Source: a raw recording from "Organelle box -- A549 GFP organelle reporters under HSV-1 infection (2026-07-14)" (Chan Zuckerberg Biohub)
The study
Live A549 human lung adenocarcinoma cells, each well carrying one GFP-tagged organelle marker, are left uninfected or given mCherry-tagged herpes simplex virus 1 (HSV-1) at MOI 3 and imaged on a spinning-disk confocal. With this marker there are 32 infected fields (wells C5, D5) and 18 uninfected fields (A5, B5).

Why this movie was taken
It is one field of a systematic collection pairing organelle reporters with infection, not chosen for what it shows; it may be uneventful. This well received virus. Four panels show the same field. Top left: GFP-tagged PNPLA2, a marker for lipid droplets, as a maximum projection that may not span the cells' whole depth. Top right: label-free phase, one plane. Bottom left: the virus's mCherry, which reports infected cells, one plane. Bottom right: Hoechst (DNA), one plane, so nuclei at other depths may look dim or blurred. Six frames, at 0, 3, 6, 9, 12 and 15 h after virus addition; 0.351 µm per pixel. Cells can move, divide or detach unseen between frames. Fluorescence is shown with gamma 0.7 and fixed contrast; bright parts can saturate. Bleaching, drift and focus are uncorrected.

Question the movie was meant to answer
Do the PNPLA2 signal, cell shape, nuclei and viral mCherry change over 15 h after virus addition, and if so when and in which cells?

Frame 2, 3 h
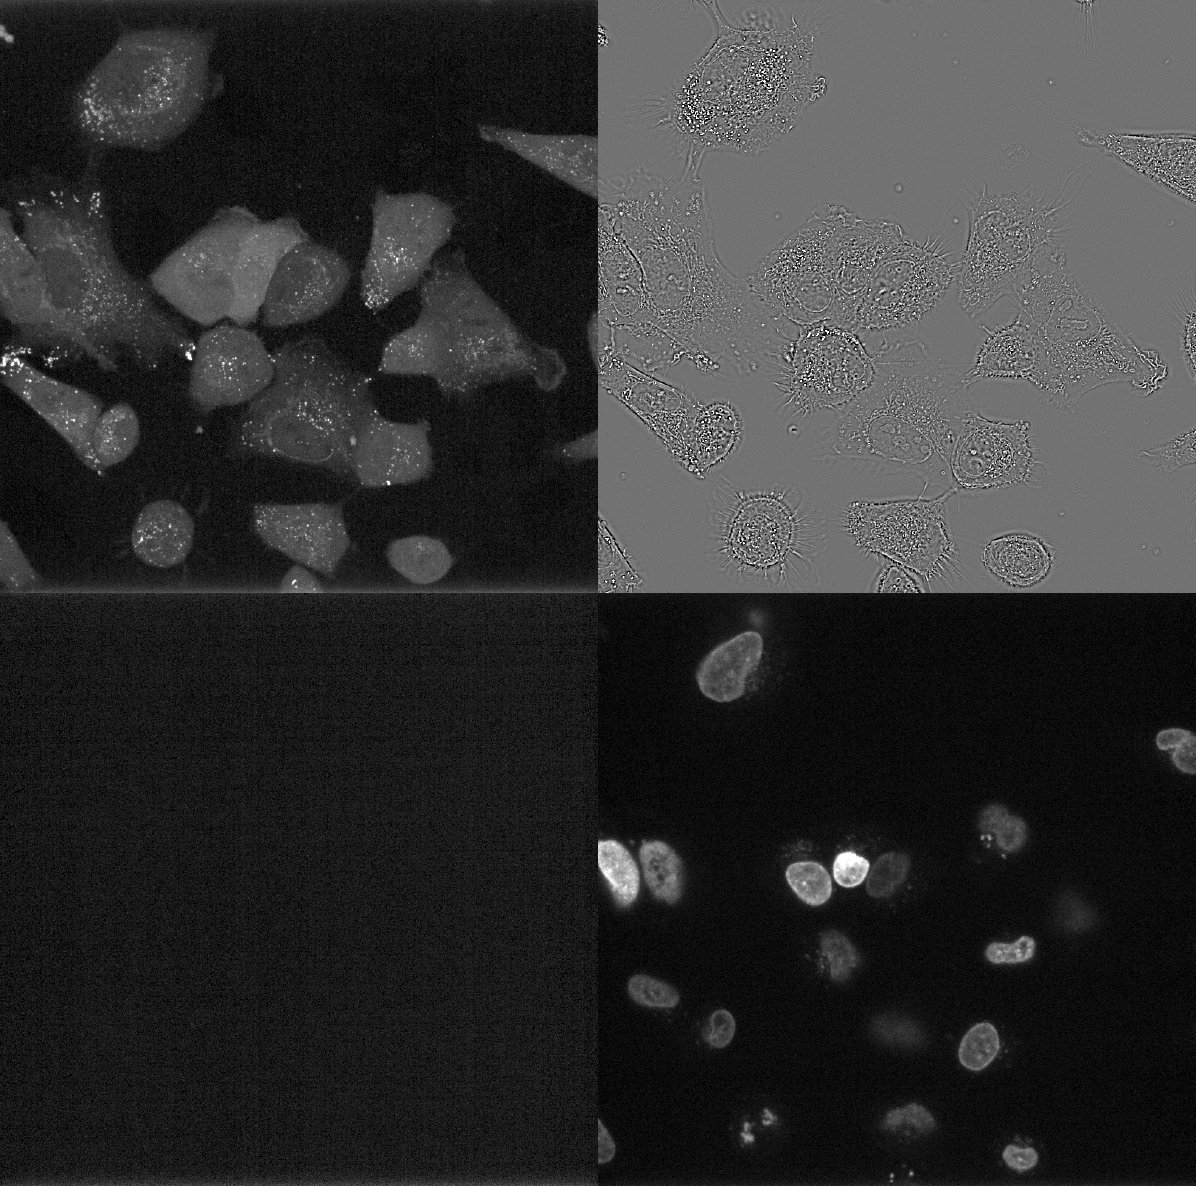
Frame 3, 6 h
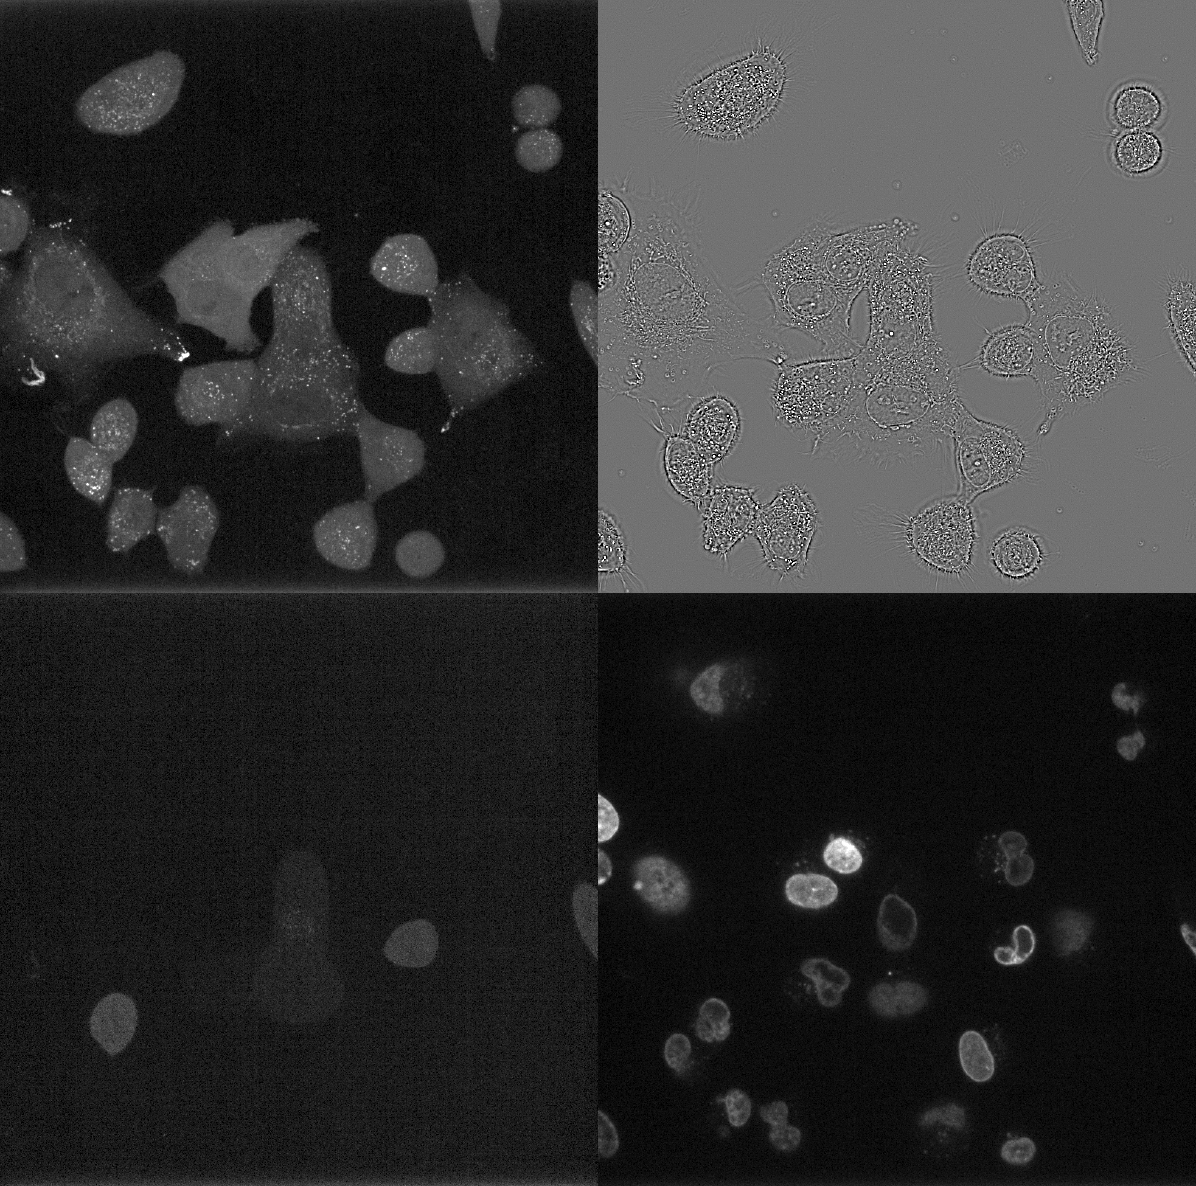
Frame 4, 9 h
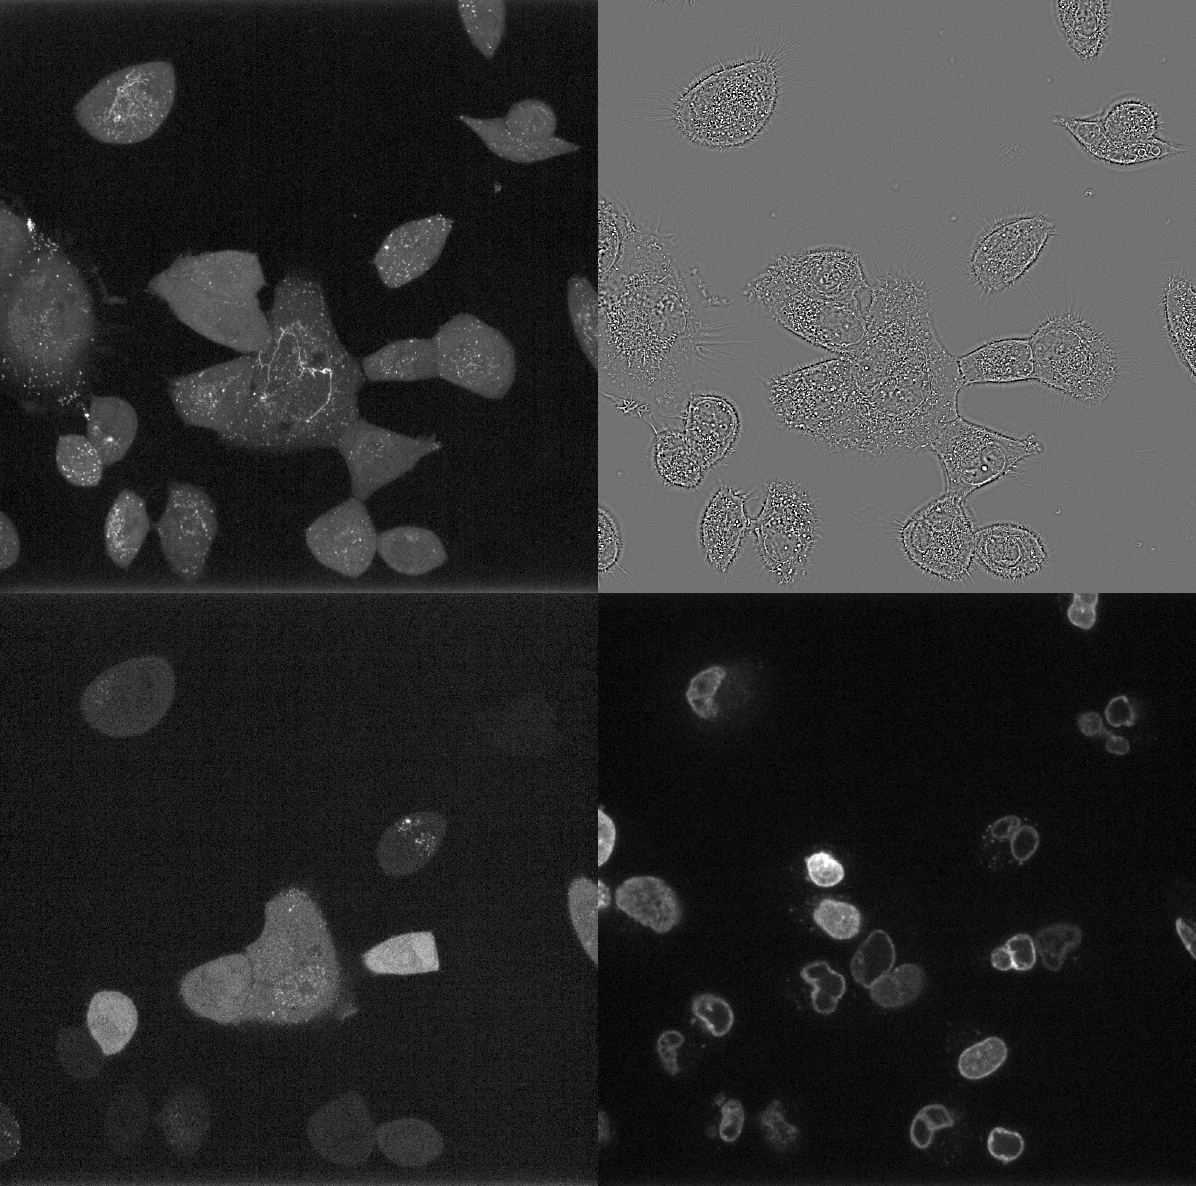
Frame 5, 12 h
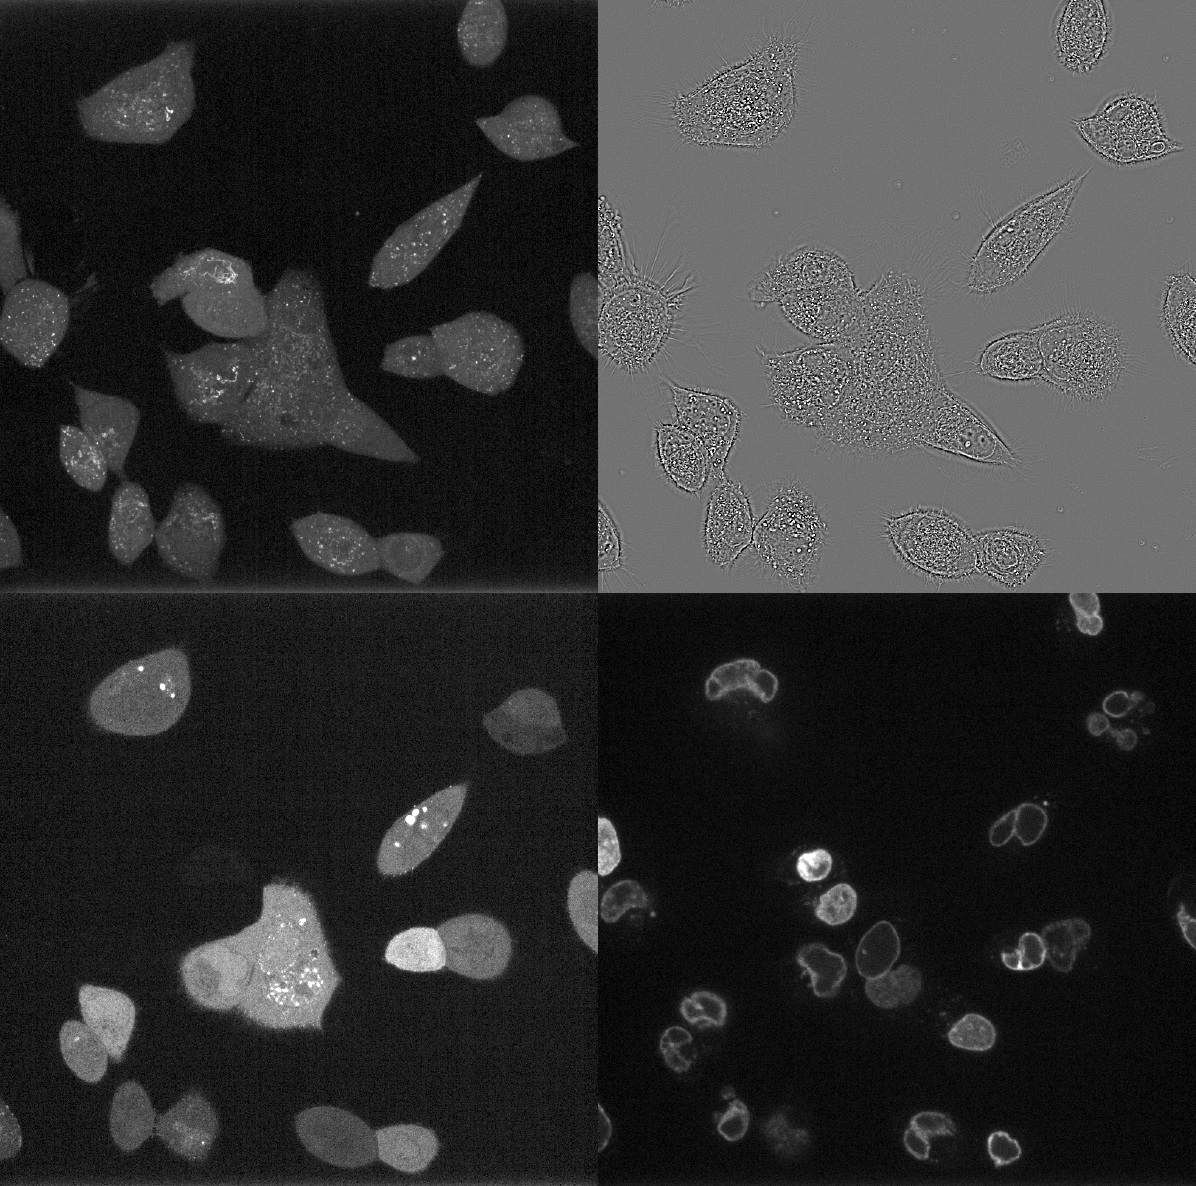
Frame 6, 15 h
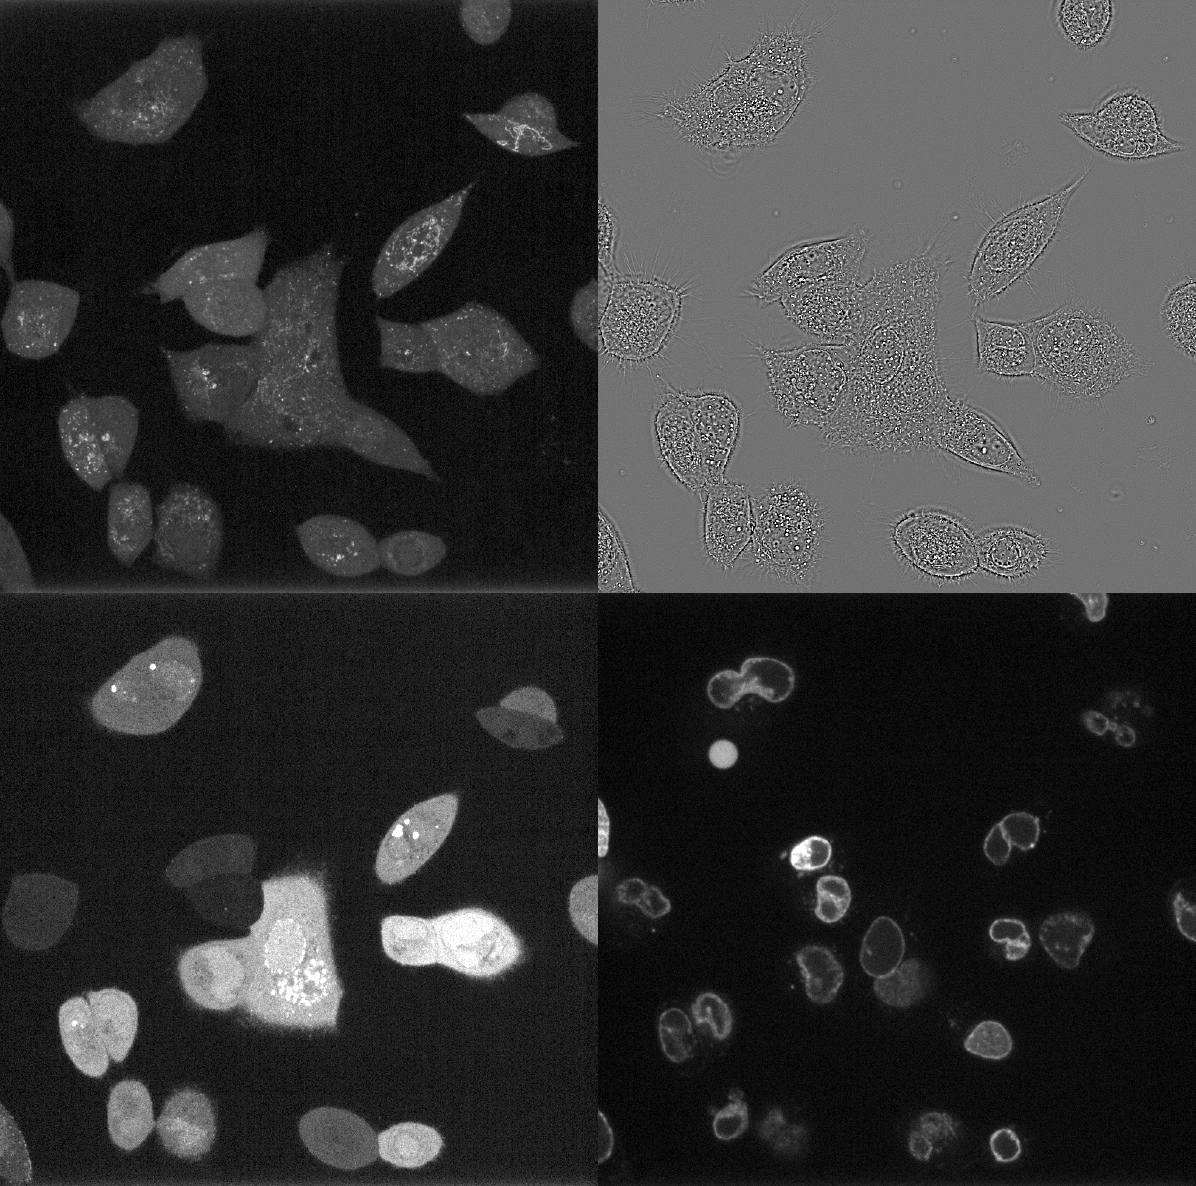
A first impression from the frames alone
PNPLA2 threads lie over or beside lobed, rim-bright nuclei, so they may follow the remodelled nuclear envelope. Frames: when matching positions are compared between panels, each clear thread, loop or net overlaps or borders the nucleus rather than the cell periphery. The lone cell's net at 15 h and the diffuse cell's loop at 12 h lie where Hoechst shows divided or lobed nuclei. Known: the outer nuclear membrane is continuous with the ER, where droplets form, and HSV-1 strongly remodels the nuclear envelope. Inference: threads could mark grooves, folds or invaginations of the envelope, or ER packed between lobes. This is an alternative to the microtubule idea in the notes. The nuclei fill much of these contracted cells and PNPLA2 is a maximum projection, so chance overlap is a serious rival.

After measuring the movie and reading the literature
Virus-linked fat-enzyme threads sit near, not along, nuclei
In some herpes-infected lung cells a fat-digesting enzyme (PNPLA2) that normally marks droplets also appears in long threads near the nucleus, but they lie over the nucleus no more than chance predicts and favour its edge only slightly, so flat images do not show that they follow the nuclear envelope.

The test that would decide this, matched 3D stacks with nuclear-envelope and ER markers, cannot be run here: GFP is a maximum projection and Hoechst one plane. Projection can place a thread lying above or below the nucleus onto it, and can hide contact with its upper surface.

PNPLA2 is a triglyceride lipase that normally marks lipid droplets as bright dots. In some infected cells it also appears in long, often branching threads, by 9 h in the main movie. By eye I found bright long threads in 4 of 4 infected movies, from both infected wells, and in 0 of 2 uninfected movies, though one of those has faint networks and short dim lines. Automatic detectors did not reproduce this contrast, because rows of dots passed as threads. Bleed-through and saturation are not the cause; infection as the cause is an association.

Do the threads follow the nucleus? In all six main-movie cell-frames most thread length is over or within 2 µm of the nucleus, so the first reader saw correctly. But the nuclei are large. Over 14 cell-frames chosen by eye, half of thread length lies over the nucleus and half would by chance, an outcome the reader listed as refuting. The rim is slightly favoured: 0.40 against 0.24 in whole cells, including one mis-trace, and 0.36 against 0.27 when threads are only nudged (10 of 14, p=0.013). Hoechst grooves and rims do not match threads overall (8 of 14, p=0.39), with two uncorrected exceptions. Five of 14, all in other movies, have a quarter or more of thread length over 2 µm outside the nucleus.

Some results point the other way. Fine GFP signal in thread cells peaks just outside the Hoechst edge, as the faint rims of uninfected cells do, and the rim test missed those faint rims. Envelope contact is therefore unproven, not excluded.

I favour cytoplasmic ER or pre-Golgi tubules near the nucleus, at about 45%. The nearest paper opened reports PNPLA2 building up on ER membranes or exit sites when droplet delivery fails (PMC3138737); it has no virus and, in the passages read, no threads. Elongated mitochondria are the main rival, then the envelope and microtubules. Identity and mechanism are untested. What is left as new is the threads in infected cells, not found in the papers searched; a search for this archive's own paper could not run. Limits: unblinded choice of cells, probably one cell used twice, uncorrected p values, unmeasured GFP-Hoechst registration.

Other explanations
1. Elongated, branched perinuclear mitochondria carrying some PNPLA2: about 20%. For: HSV-1 mitochondria elongate and branch (PMC9262197) and move toward the nuclear envelope by 12 h (PMC11045090). Against: often only a few very long threads per cell; no evidence found here that PNPLA2 marks mitochondria. Untested.

2. Nuclear-envelope folds, grooves or outer membrane (the first reader's idea): about 15%. For: rim excess under two nulls (11/14 and 10/14); 2 of 14 with uncorrected Hoechst-ridge excess; fine GFP signal in thread cells peaks just outside the Hoechst rim (1.36 times cell mean at 1-2 µm), strongly in the large cell (2.44) and the upper pair (2.14), and uninfected rims peak in the same bin (1.77). Against: overlap equals chance, one of the first reader's own refuting outcomes; no overall Hoechst-ridge match; 5 of 14 leave the nucleus substantially.

3. Membrane tubules aligned on rearranged microtubules: about 15%. For: long curved paths; bundles encircle nuclei with RING-mutant ICP0 virus (PMC2882321). Against: that paper reports that wild-type HSV-1 disperses microtubules into globular bodies. Untested.

4. Chance overlap in contracted cells: accounts for the over-nucleus part (0.50 vs 0.50), not for the small rim excess.

5. Bleed-through, focus, saturation or projection creating the threads themselves: under 5%. Projection could join separate structures or flatten threads onto nuclei.

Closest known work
Nearest: PMC3138737 (opened in passages): ATGL accumulates on ER or ER exit sites when droplet delivery is blocked. Same protein; no virus and no long threads in the passages read. Left as new: bright long PNPLA2 threads in HSV-1-infected cells; envelope contact is not established.
PMC9262197 (opened in passages): HSV-1 infection; juxtanuclear vesicles rise, droplets transiently enlarge, mitochondria elongate and branch. Similar place and shape; no PNPLA2.
PMC11045090 (opened in passages): mitochondria elongate and approach the nuclear envelope by 12 h. Different marker.
PMC2882321 (opened in passages): ICP0 bundles or disperses microtubules; RING-mutant bundles encircle nuclei. Similar shape, different protein.
PMC5676043 (opened in passages): 400 tagged host proteins imaged live with HSV-1; no PNPLA2 in the passages found.
PMC7316345 (opening seen only): ATGL in hepatitis C assembly; no HSV-1.

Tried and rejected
Automatic thread counting (a check crashed): both working detectors traced rows of puncta and cell edges as threads and gave similar or higher values at 0 h and in uninfected movies than in late infected frames. They do not support an infected-only claim; that rests on unblinded viewing. In hand-outlined cells traces were usable but missed dim parts.

Positive control: the rim test on three dim uninfected GFP rims did not show enrichment (observed vs null 0.18/0.19, 0.54/0.30, 0.16/0.25), so it is insensitive to faint rims 1-2 µm outside the Hoechst edge and its modest result for threads does not exclude envelope contact. The detection-free radial profile did show those rims (1.77 vs 1.36 in thread cells, same bin).

Orientation to the rim: most means 29-50 degrees, with one 13 (the mis-trace) and one 75; values under 45 lean towards parallel. No null was run, so it is not relied on.

Not run: blinded scoring, GFP-Hoechst registration, matched 3D test, correction for multiple tests.

